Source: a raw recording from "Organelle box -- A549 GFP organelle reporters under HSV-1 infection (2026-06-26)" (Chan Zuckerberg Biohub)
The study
Live human lung adenocarcinoma A549 cells, each well carrying one GFP-tagged organelle marker (six markers in all), are left uninfected or infected with mCherry-tagged herpes simplex virus 1 (HSV-1) at MOI 3. They are imaged on a spinning-disk confocal every 3 h.

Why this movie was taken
It is one infected field of many in a collection pairing organelle reporters with a viral signal; it was not chosen for what it shows. For this marker there are 32 infected fields (wells B4, C4) and 9 uninfected fields (well A4). Top left: GFP-tagged ACTB (actin cytoskeleton), maximum projection that may not span the cells' whole depth. Top right: label-free phase reconstructed from brightfield, one plane. Bottom left: viral mCherry, which fills infected cells, one plane. Bottom right: Hoechst (DNA), one plane. Seven frames, at 0, 3, 6, 9, 12, 15 and 18 h after virus was added; 0.352 µm per pixel. Fluorescence is shown with gamma 0.7 and fixed contrast, and the brightest parts can saturate. Bleaching, drift and focus are uncorrected. Cells can move, divide or detach unseen between frames. Fields of one well may overlap and are not independent replicates.

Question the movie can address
Do the actin reporter, cell shape, viral signal and DNA stain change over 18 h after virus addition, and if so, how and when?

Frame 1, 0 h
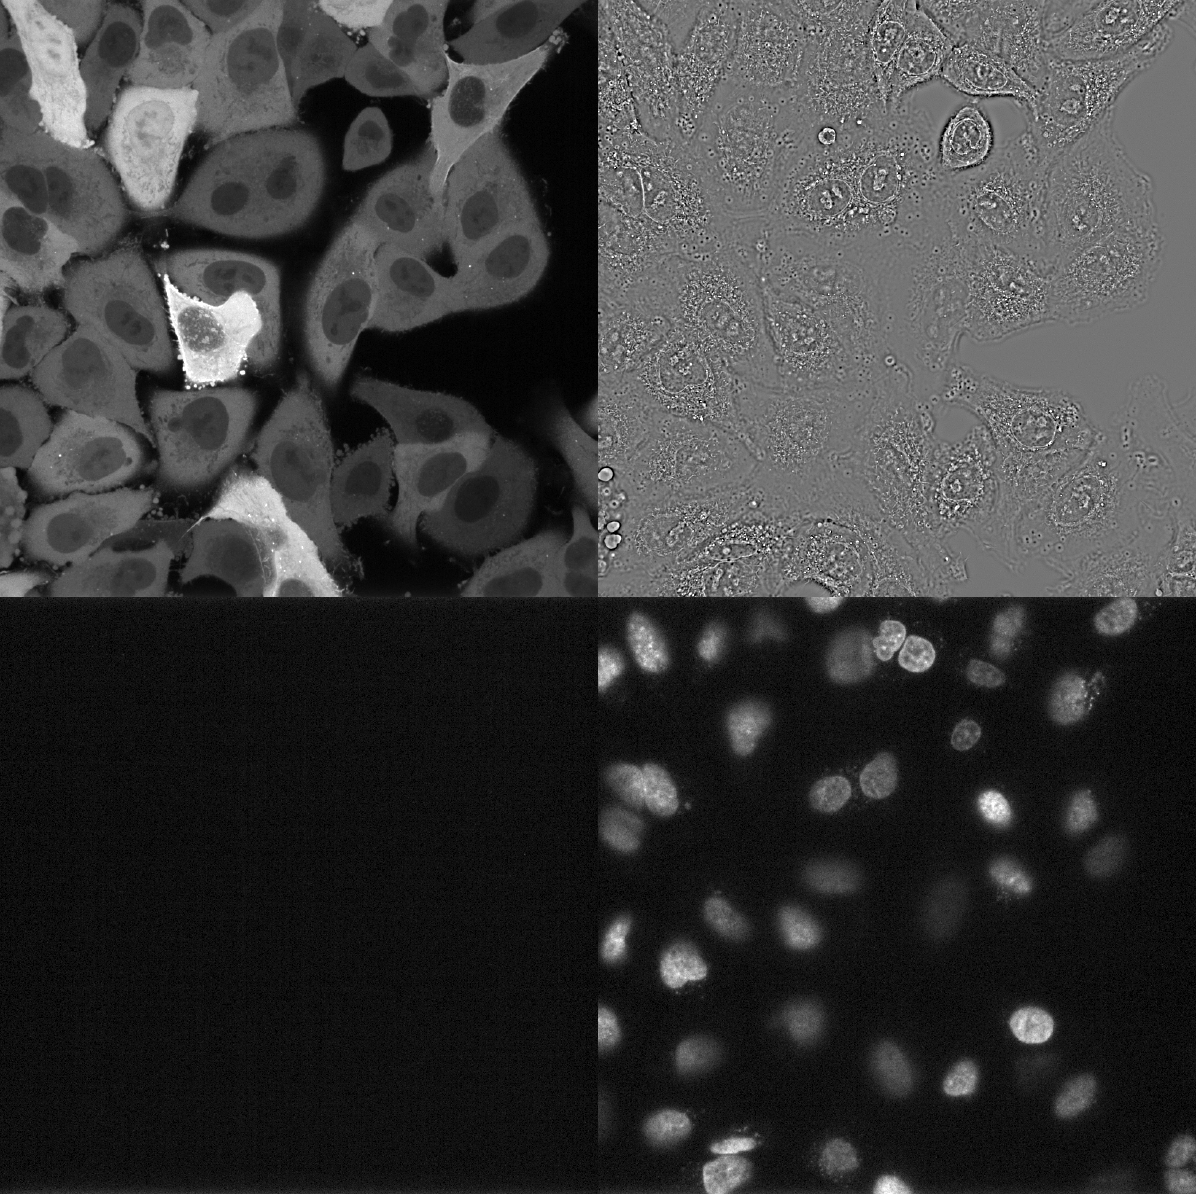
These A549 lung epithelial cells form a flat, partly confluent sheet in which actin cycles between soluble monomers and filaments that support the cortex, protrusions and adhesions. HSV-1 fuses with the host membrane and sends its capsid along microtubules to the nucleus, where viral genes are expressed in waves and viral DNA is copied. The experiment asks whether cell architecture changes as that programme runs, with mCherry reporting viral expression.

At 0 h the cells look uninfected: mCherry is at background, as expected before viral genes have been expressed. Most cells are well spread and touch their neighbours, with thin lamellae at the gap edges and granular organelles around the nucleus. GFP-actin is mostly diffuse in the cytoplasm and darker in nuclei, consistent with the known export of actin from the nucleus. Few stress fibres stand out, probably because the soluble pool dominates and tagged actin enters some filaments poorly. Small spikes and beads line some margins. A few cells are far brighter, most likely from uneven reporter expression. Hoechst marks mostly smooth oval nuclei with textured chromatin; differences in their sharpness partly reflect the single plane. A few cells are already rounded or compact, so rounding alone will not prove infection.

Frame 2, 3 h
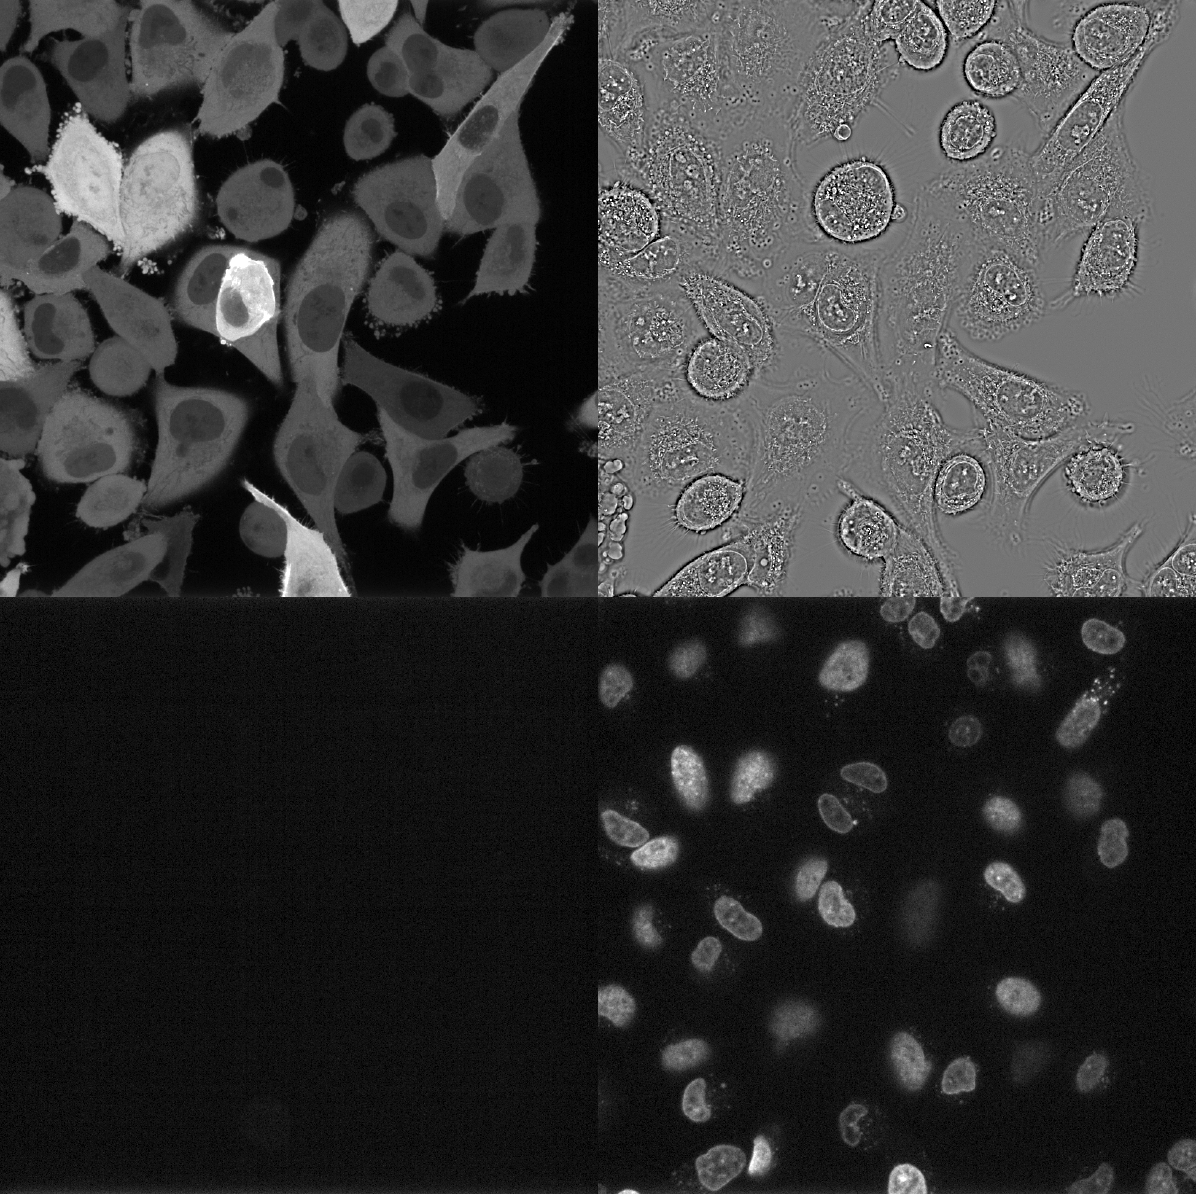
The sheet is coming apart: many cells are pulling in their margins and giving up contact with neighbours and substrate, and the cell-covered area falls from about 78% to 64% of the field. A binucleate cell that was flat at 0 h is now a sphere with both nuclei intact, so it is not rounding for mitosis. Other cells have become round or spindle-shaped, with spikes that look like retraction fibres and beaded, bleb-like edges. The brightest actin cell has also compacted. This probably reflects weakened adhesions under cortical tension. GFP-actin remains mostly diffuse, with no obvious new stress fibres, so the change shows as shape rather than a clear filament rearrangement.

mCherry is still near background, except for a faint signal in one rounded cell with an indented nucleus. Early HSV-1 proteins could loosen adhesion before a reporter accumulates and matures, so rounding could precede visible signal. Three uninfected fields on the same imaging schedule stay flat and slightly widen their cover, so the retraction goes with infection rather than imaging, although the inoculum itself could contribute. About a quarter of nuclei now show Hoechst rims brighter than their centres; early chromatin reorganisation is possible, but rounding also shifts nuclei relative to the single plane.

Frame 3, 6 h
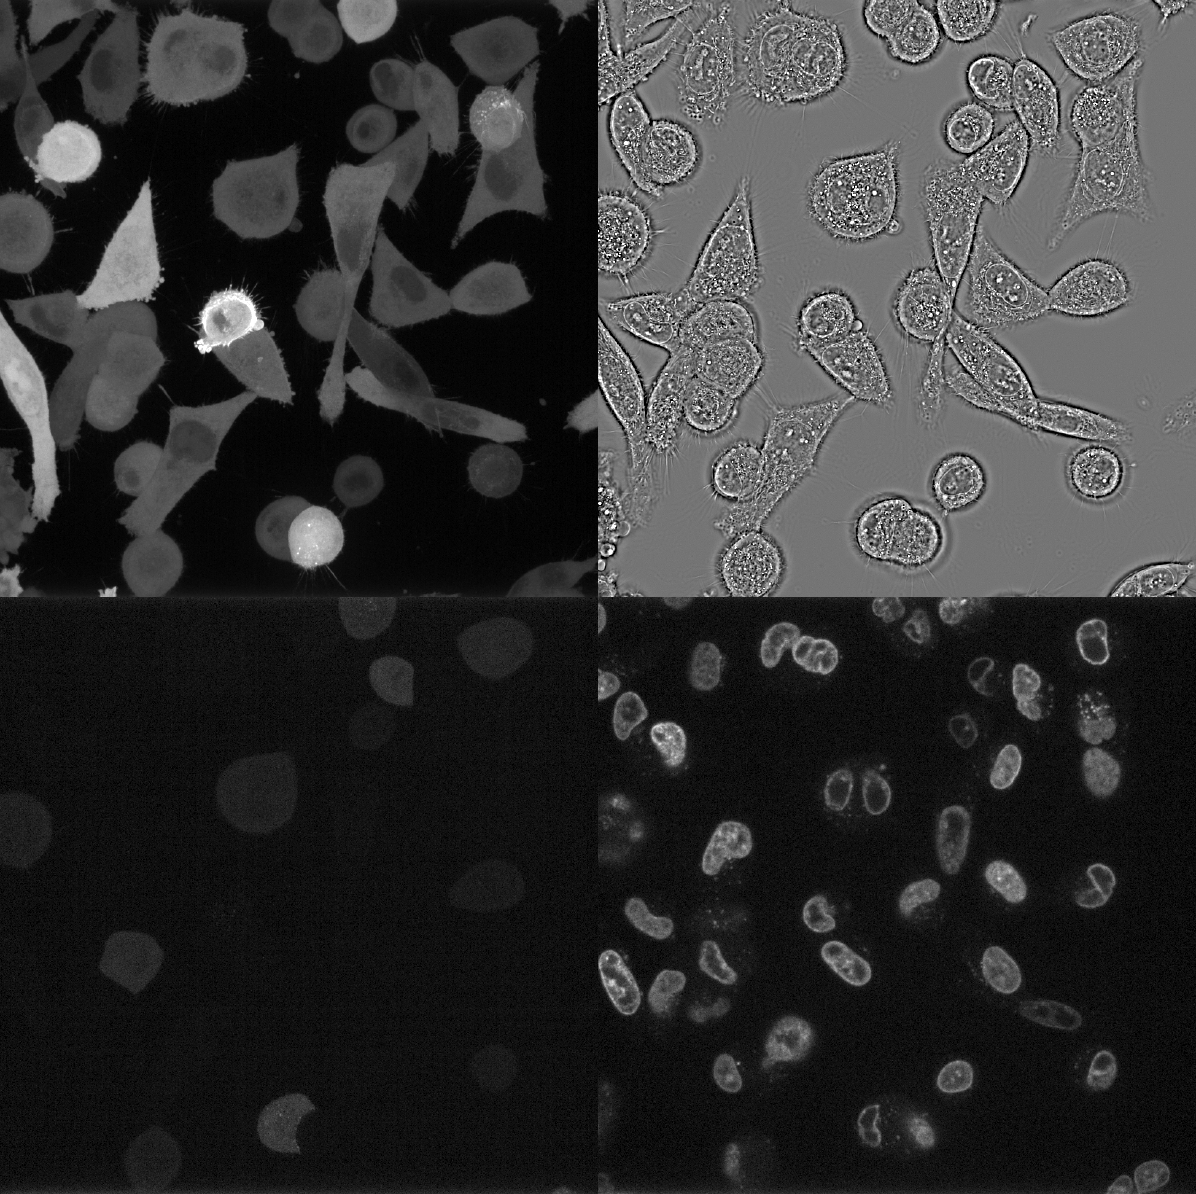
Viral gene expression has now become visible: faint mCherry fills about ten cells, at different levels, so the cells are not moving through infection in step. The cell that was just detectable at 3 h is now among the brightest, and its indented nucleus has a Hoechst rim around a dark interior. The binucleate cell is also positive, with both nuclei hollowed. Roughly half of the nuclei now have rims brighter than their centres, more than the number of clearly mCherry-positive cells, and such rims were absent at this time from two uninfected fields. This strengthens the case for chromatin reorganisation; in other HSV-1 infections, growing replication compartments push host chromatin to the nuclear edge (PMC6832731), though neither viral DNA nor the compartments are labelled here.

Retraction has continued at least as strongly as before, with cell cover falling from about 64% to 44% and leaving spheres and spindles with fine fibres. Many shrunken cells still lack mCherry, so rounding precedes detectable expression in these cells or has another cause. It is not strictly one-way, since the binucleate cell has regained a pointed, attached edge.

GFP-actin stays diffuse, but the nuclei no longer stand out as dark: the typical nuclear-to-cytoplasmic ratio rises from about 0.6 to 0.86. Rounding puts cytoplasm above and below the nucleus in the projection, so this need not mean that actin has entered it. The brightest cell shows a spiky cortical ring, probably surface gathered up as it rounded.

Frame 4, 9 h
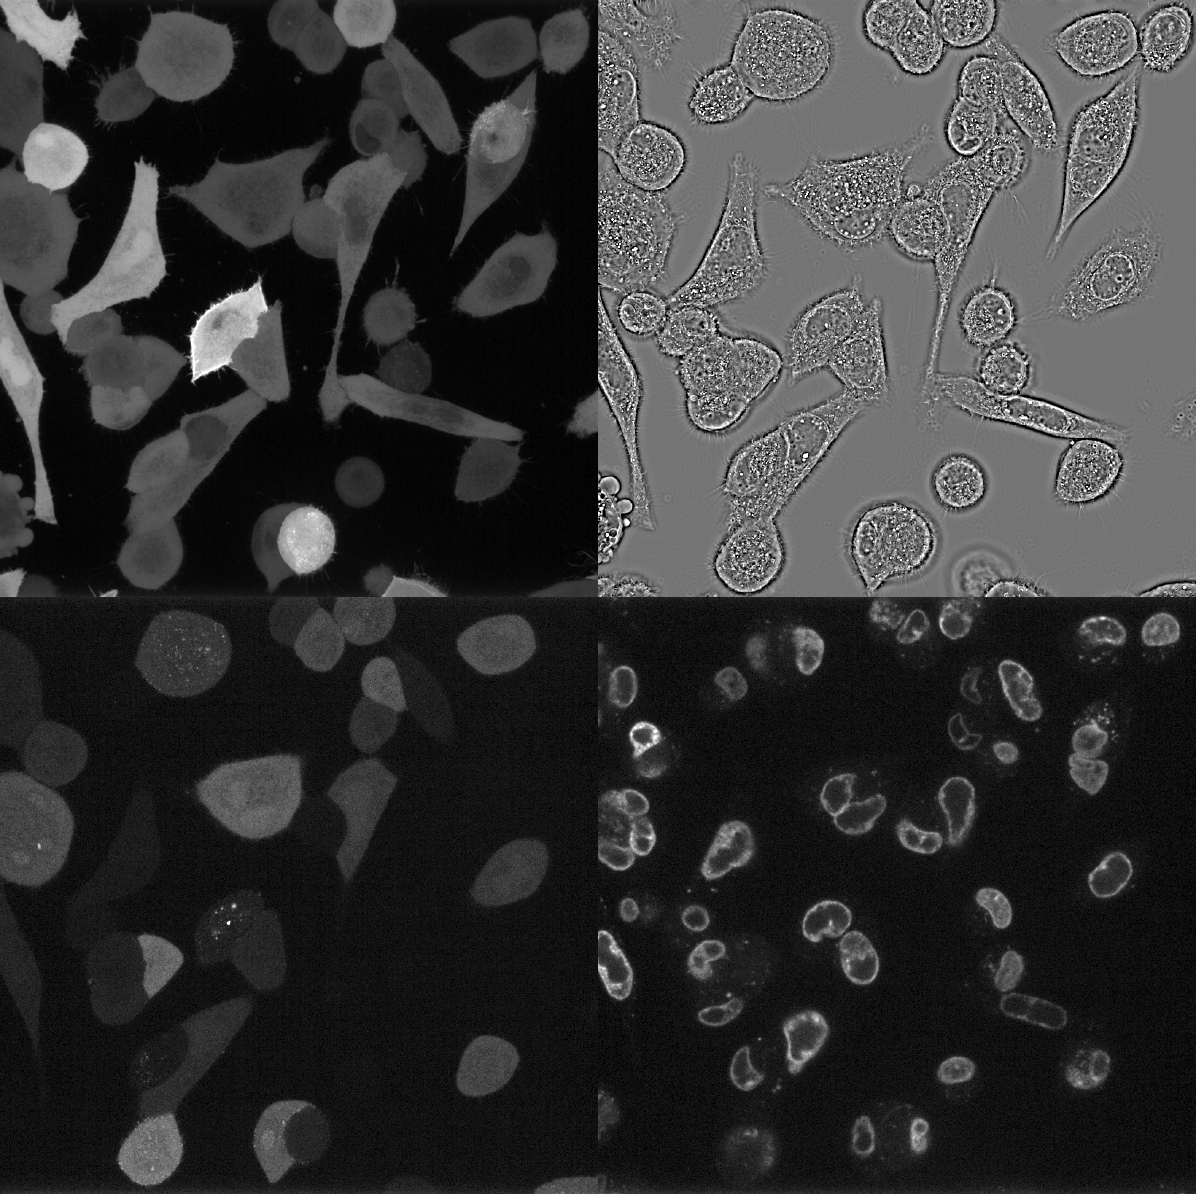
Viral expression now spreads through most of the field: nearly thirty cells carry mCherry, about two-thirds of the nuclei in view, and the early positives are brighter, although levels still differ widely. Several cells that were rounded or faceted and still mCherry-negative at 6 h are now positive, which supports shape change preceding detectable reporter in at least some of them. A few cells also contain mCherry puncta, some of them over the nucleus, perhaps viral assemblies or reporter aggregates.

Hoechst rims around dark interiors are now seen in about two-thirds of nuclei, as expected if viral replication is displacing host chromatin. The rounding is clearly reversible: the brightest actin cell has spread from a spiky sphere into a polygon with actin-rich, concave edges, suggesting tension between renewed adhesions, and the strongly positive binucleate cell has extended pointed arms. A cell at the edge of the field keeps the large blebs it has carried since 0 h, so its blebbing is not a response to viral expression.

GFP-actin stays mostly diffuse. An infected cell that re-spreads shows its nucleus dark again, its nuclear-to-cytoplasmic ratio dropping from 0.96 to 0.61, so much of the earlier fading of nuclear contrast came from rounding. In two bright elongated cells the nuclear region still looks brighter than the cytoplasm, but bright cells of this kind already had pale nuclei at 0 h, so this probably comes with high reporter expression rather than infection.

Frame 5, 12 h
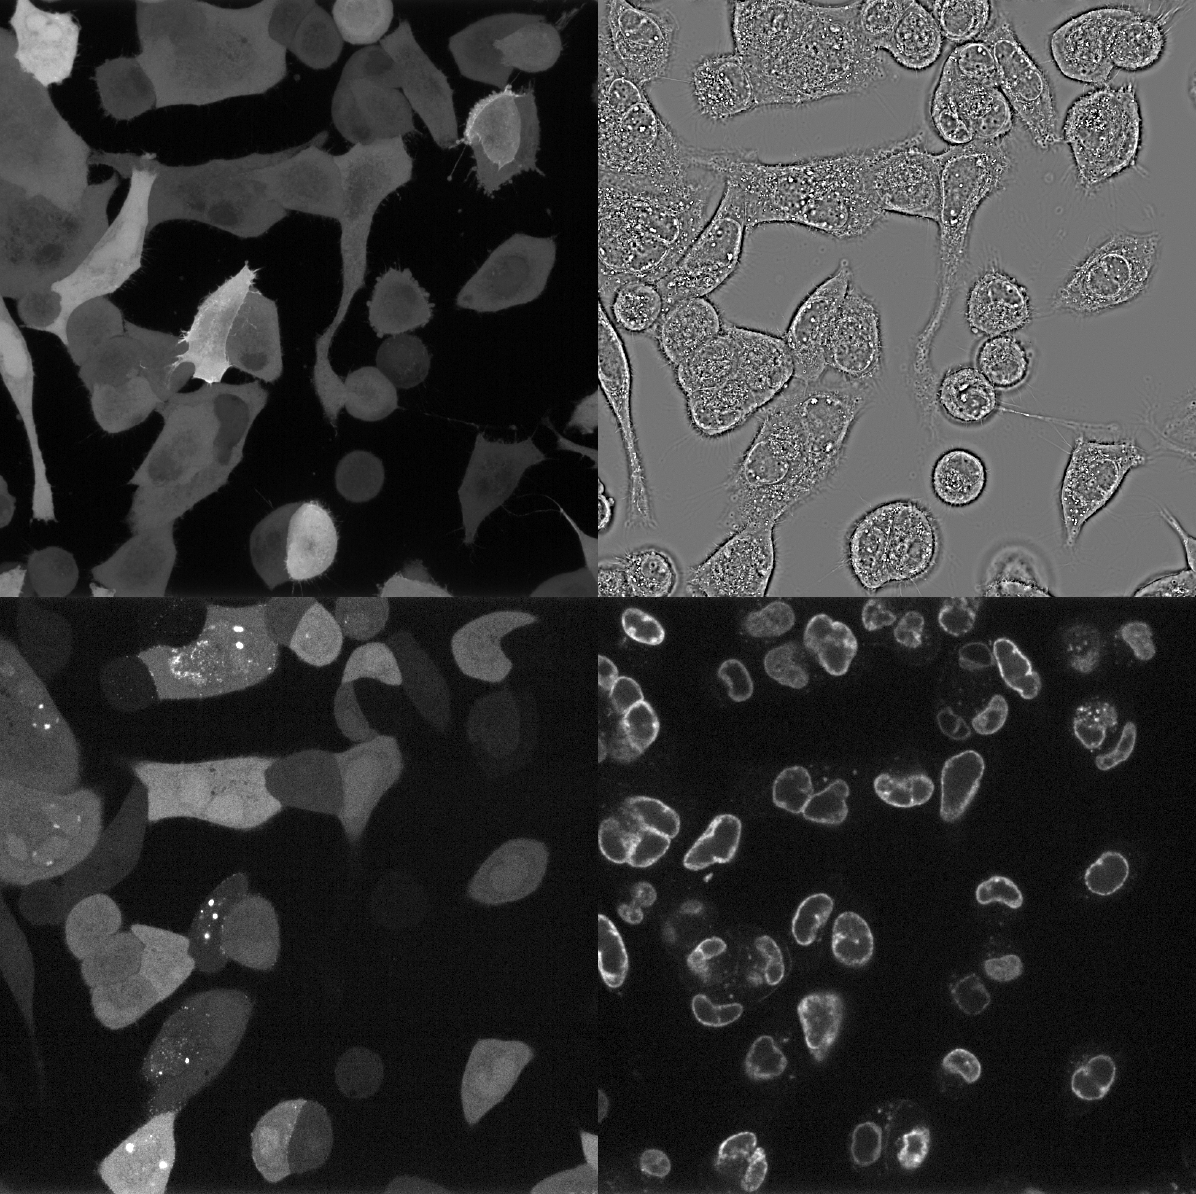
Infected cells are rebuilding attachments while viral expression climbs, so a spread shape does not mean a cell has escaped infection. A large mCherry-positive cell that was round at 9 h has flattened into a broad polygon, and the binucleate cell has stretched to rejoin neighbours. The opposite also occurs: a spindle cell seems to have collapsed into a sphere, leaving a long, thin process, probably a retraction fibre. Cell cover has stopped falling and edges up to about half the field. Adhesion and cortical tension therefore remain in flux, without a uniform switch in GFP-actin from diffuse to filamentous.

Most nuclei in view, about 36 of 42, now lie in mCherry-positive cells, including nearly all members of a tight cluster, either from slower primary infections or from spread between neighbours. Large mCherry bodies have appeared in several cells and overlap Hoechst-outlined nuclei; nuclear viral assemblies or reporter aggregates are likely, although finer cytoplasmic grains could be vesicular. Hoechst rims persist, consistent with continued chromatin displacement, and nuclei are beginning to enlarge: their median area in the plane rises from about 144 to 183 µm². In other HSV-1-infected cells the nucleus also swells by about 12 h as replication compartments expand (PMC6832731).

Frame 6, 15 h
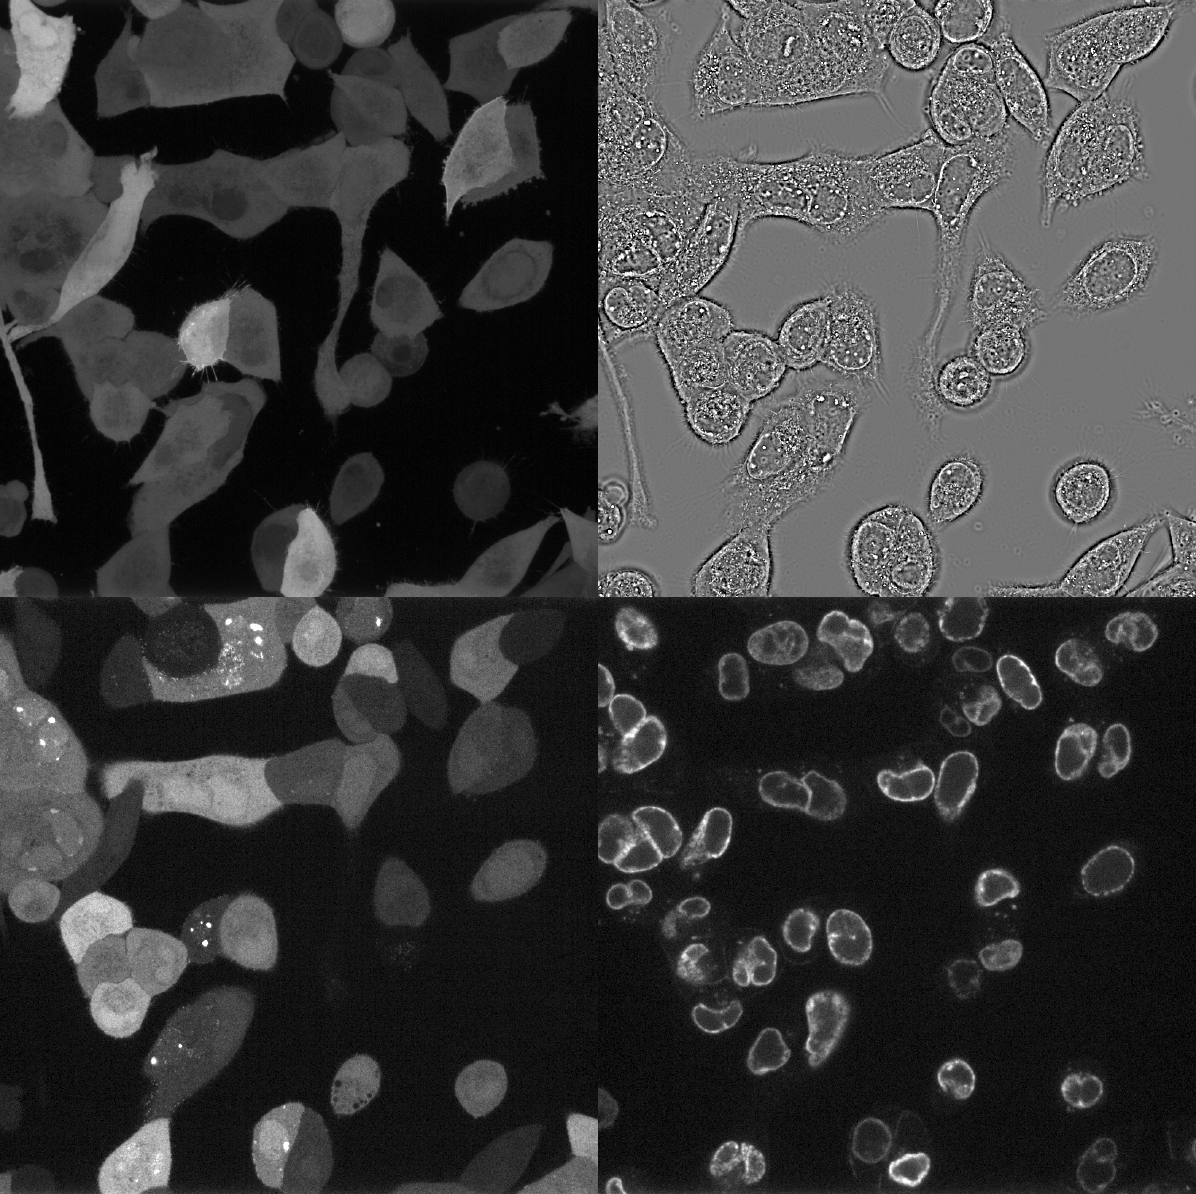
The infected cells are accumulating more viral product while still changing shape in both directions. mCherry rises in the tight cluster, whose members now bulge apart and show nuclei as distinct areas, and in a formerly dim round cell that has become oval. Round, dark gaps in this cell's signal are probably vacuoles that exclude the reporter.

A spiky round cell has gained a pointed, attached shape as its mCherry rose, and the spiky cell of a neighbouring pair has spread into a tail. Conversely, the brightest actin cell has compacted again, and a spread positive cell appears to have rounded up, keeping fine retraction fibres. Viral expression alone therefore does not set shape; adhesion strength and cortical tension probably decide it cell by cell.

Hoechst rims persist in most positive cells, whereas a nearly mCherry-negative cell pressed into a strongly infected one retains a more evenly textured nucleus, fitting infection-linked chromatin displacement. Nuclei keep swelling. In one isolated, flat cell the nucleus grows from about 203 to 275 µm², its Hoechst rim is now clearly beaded, and its nuclear GFP-actin climbs from 0.75 to 0.98 of the cytoplasm without a marked change in shape. GFP-actin elsewhere remains mainly diffuse. Nuclear exclusion of actin may be failing in this cell, perhaps through slower export or a leakier envelope, although the projection cannot prove it.

